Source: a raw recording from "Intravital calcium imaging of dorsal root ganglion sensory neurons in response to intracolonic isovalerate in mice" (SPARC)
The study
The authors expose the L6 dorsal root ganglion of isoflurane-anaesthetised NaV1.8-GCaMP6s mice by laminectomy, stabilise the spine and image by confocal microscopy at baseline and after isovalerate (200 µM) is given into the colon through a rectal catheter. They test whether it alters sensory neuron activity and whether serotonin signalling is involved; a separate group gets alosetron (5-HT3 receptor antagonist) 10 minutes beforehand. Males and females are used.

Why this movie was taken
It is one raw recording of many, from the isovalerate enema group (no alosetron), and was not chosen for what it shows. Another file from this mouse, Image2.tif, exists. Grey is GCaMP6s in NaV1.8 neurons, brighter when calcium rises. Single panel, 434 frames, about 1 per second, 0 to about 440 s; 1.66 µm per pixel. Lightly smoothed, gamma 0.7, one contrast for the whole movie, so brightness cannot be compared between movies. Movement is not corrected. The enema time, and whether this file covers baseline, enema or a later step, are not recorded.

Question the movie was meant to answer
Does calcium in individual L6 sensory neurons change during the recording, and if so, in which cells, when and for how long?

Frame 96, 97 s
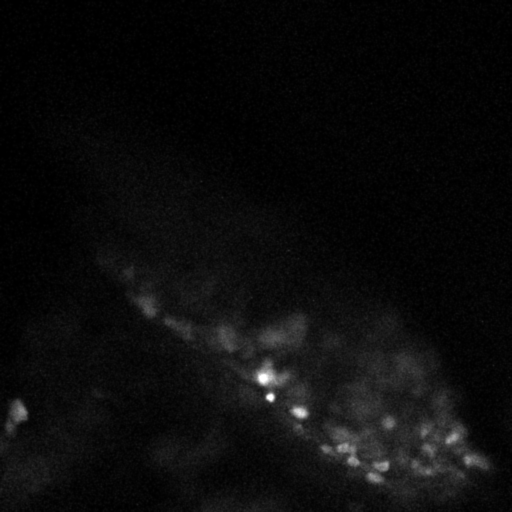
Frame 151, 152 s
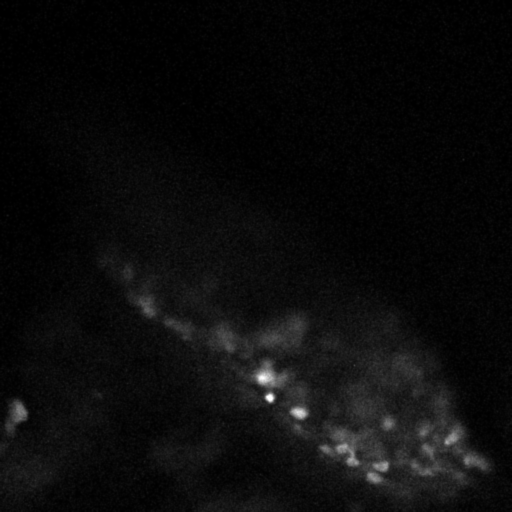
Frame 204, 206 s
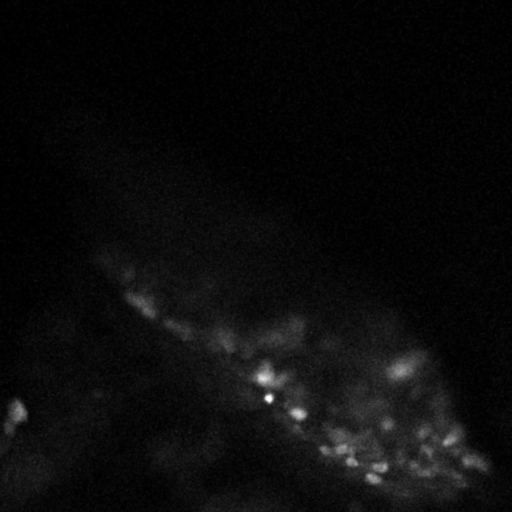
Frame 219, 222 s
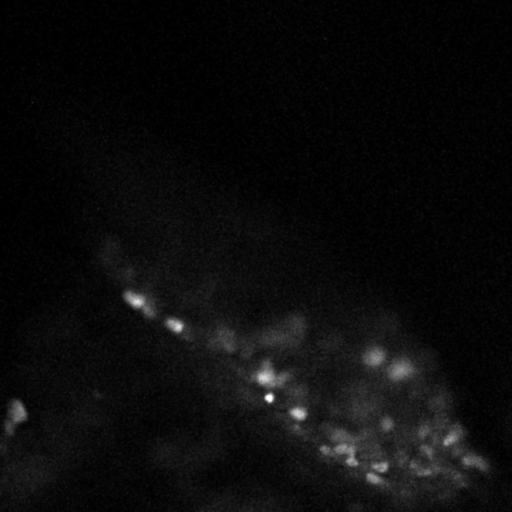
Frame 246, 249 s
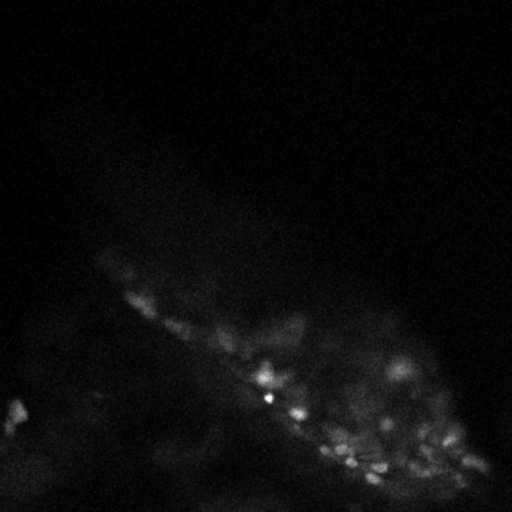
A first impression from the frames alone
Separated neurons fire in shared episodes that reportedly recur at nearly the same frame numbers in the same mouse's other file. This movie shows separated somata rising together near 70, 194-222, 258 and 317-333 s while the bright neighbouring somata stay flat. The summary reports that four of these cells fire at nearly the same frame numbers in Image2.tif, with different fine structure and focus. If the files are separate runs, independent spontaneous firing is unlikely, and a step or pump delivered at a fixed time, such as enema start, distension or catheter handling, becomes the leading guess. A dull alternative must be excluded first: the two files could be two planes or two exports of one acquisition.

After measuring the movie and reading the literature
Same nerve cells fire on a repeated timetable
In one mouse, six sensory nerve cells fired at nearly the same times after the start of two separate recordings, most clearly in one 50-second episode, which suggests that something was done to the animal twice on the same timetable, although no log shows what.

No acquisition times, stage depth or enema log are available, so the cause cannot be tested here. The first reader's observation holds in part of its detail: separated neurons fire in shared episodes, and the main episodes recur in this mouse's other file.

Six of six matched cells fire in the strongest episode in both files. The lower marginal cell starts at frame 189 in Image1 and 188 in Image2, a large interior cell at 198 in both, a far margin cell at 203 in both, and the other three at 199-211. The interior cell stays bright for about 45-50 frames. In a later episode from about 310, four of six fire in both and the same two stay silent.

With one file slid against the other, zero shift matches 14 of 19 Image2 events; the average shift matches 2.5, and zero stays best when any one cell is left out. The reverse is weaker: 15 of 29 Image1 events find a partner. The early episode near 70 repeats in only one of six cells, and the event near 258 involves different cells. Synchrony within Image1 alone is mostly no better than chance. So the evidence rests on about two shared episodes in one mouse.

Image processing is unlikely to have produced it. Each file is a sequence of single frames, not a projection; smoothing, gamma and scaling cannot place events at the same frames in two files. Two neighbouring interior cells overlap out of focus in Image1, so they may not be fully independent there, but they are separate in Image2. Frame counts, focus, motion steps and noise argue against one acquisition saved twice. Movement at onsets is absent in Image1 and slight in Image2.

The best explanation, about 0.65, is an event delivered at the same times in two runs. Catheter filling is a natural candidate because colon stimuli drive such neurons, but this is inference. The main rival, about 0.2, is an internal rhythm: one cell fires every 120 frames. It fits worse at 120-frame shifts, and its next beat is missing from Image2, but an irregular rhythm remains possible.

None of four other mice shows the timetable. The nearest opened paper, PMC10501318, already shows sacral DRG cells answering colon stimuli in vivo. What remains is a practical caution for this mouse: without the log, these responses cannot be credited to isovalerate.

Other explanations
1. Internal rhythm near 120 frames (colonic contractions, bladder, heating) that fell at the same phase in both runs: about 0.2, the main rival. For: C fires at 68, 188, 311 and 70, 187, 310. Against: +-120-frame shifts fit far worse; the next beat, near 431, is missing in Image2 in 6 of 6 cells (C only 2.5 SD, at 451). Irregular contractions could skip a beat, and a chance phase match within 5 frames is about 1 in 12 by inference, so it is not excluded.

2. One acquisition exported twice or as two planes: about 0.03. Against: 434 vs 469 frames, different focus, Image2 steps at about 30, 77 and 123 absent from Image1, jitter correlation 0.06 and 0.03, noise correlation 0.0003, different fine structure (C bursts at 100-132 and E at 236 only in Image1). Needed and not runnable: acquisition metadata.

3. Independent spontaneous firing: about 0.05. Spontaneous firing is common in DRG (PMC11017743), and a cell at (384,402) fires regularly with no match in Image2. Zero-lag alignment of six cells argues against it.

4. Focus or movement making cells appear to flash: about 0.04. With responders masked, displacement in Image1 at onsets is no larger than in quiet windows; tissue rings change 15% or less while D brightens about 4-fold. Image2 moves slightly at onsets, up to 0.12 px after registration; too little for a 4-fold rise in a soma several pixels wide, though axial movement was not measured directly.

5. Response to scan start: about 0.03. Start-locked, but 0 of 4 other mice show it.

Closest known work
Nearest opened: PMC10501318 (passages). In vivo sacral S1 DRG GCaMP6f during colonic brush and balloon stimuli, with cells tracked across stimulus epochs. Same: colon stimuli drive identified DRG cells in live mice. Differs: known stimuli, 40 s epochs, S1 rather than L6.
PMC6513768 (passages): ex vivo L6, stepped distension and shear, low- and high-threshold classes. Same ganglion; differs in being ex vivo with known pressure.
PMC7991386 (passages): ex vivo two-plane recording with program-controlled distension.
PMC11017743 (passages): spontaneous activity in vivo in L4 DRG.
PMC13257258 (passages): review describing the probable parent study; responder rates only.
What is left as new: only that, in one mouse, six L6 cells repeat their firing times across two files whose stimulus is not recorded.

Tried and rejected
Duplicate export by jitter, noise and motion steps: no support. Free lag, time stretch and leave-one-cell-out: zero lag and equal scale hold. Continuing 120-frame rhythm: no beat near 431 in Image2. Same windows in four other mice: no excess. Within-Image1 synchrony by itself: not significant except near 70. Exact repeat of the events near 70 and 258: rejected. Image2 coactivity at frame 106 is not counted as biology because it lies between that file's motion steps at 77 and 123. G was first listed as a control, which was wrong: it fires with the episodes in Image1; alignment is now reported without it.

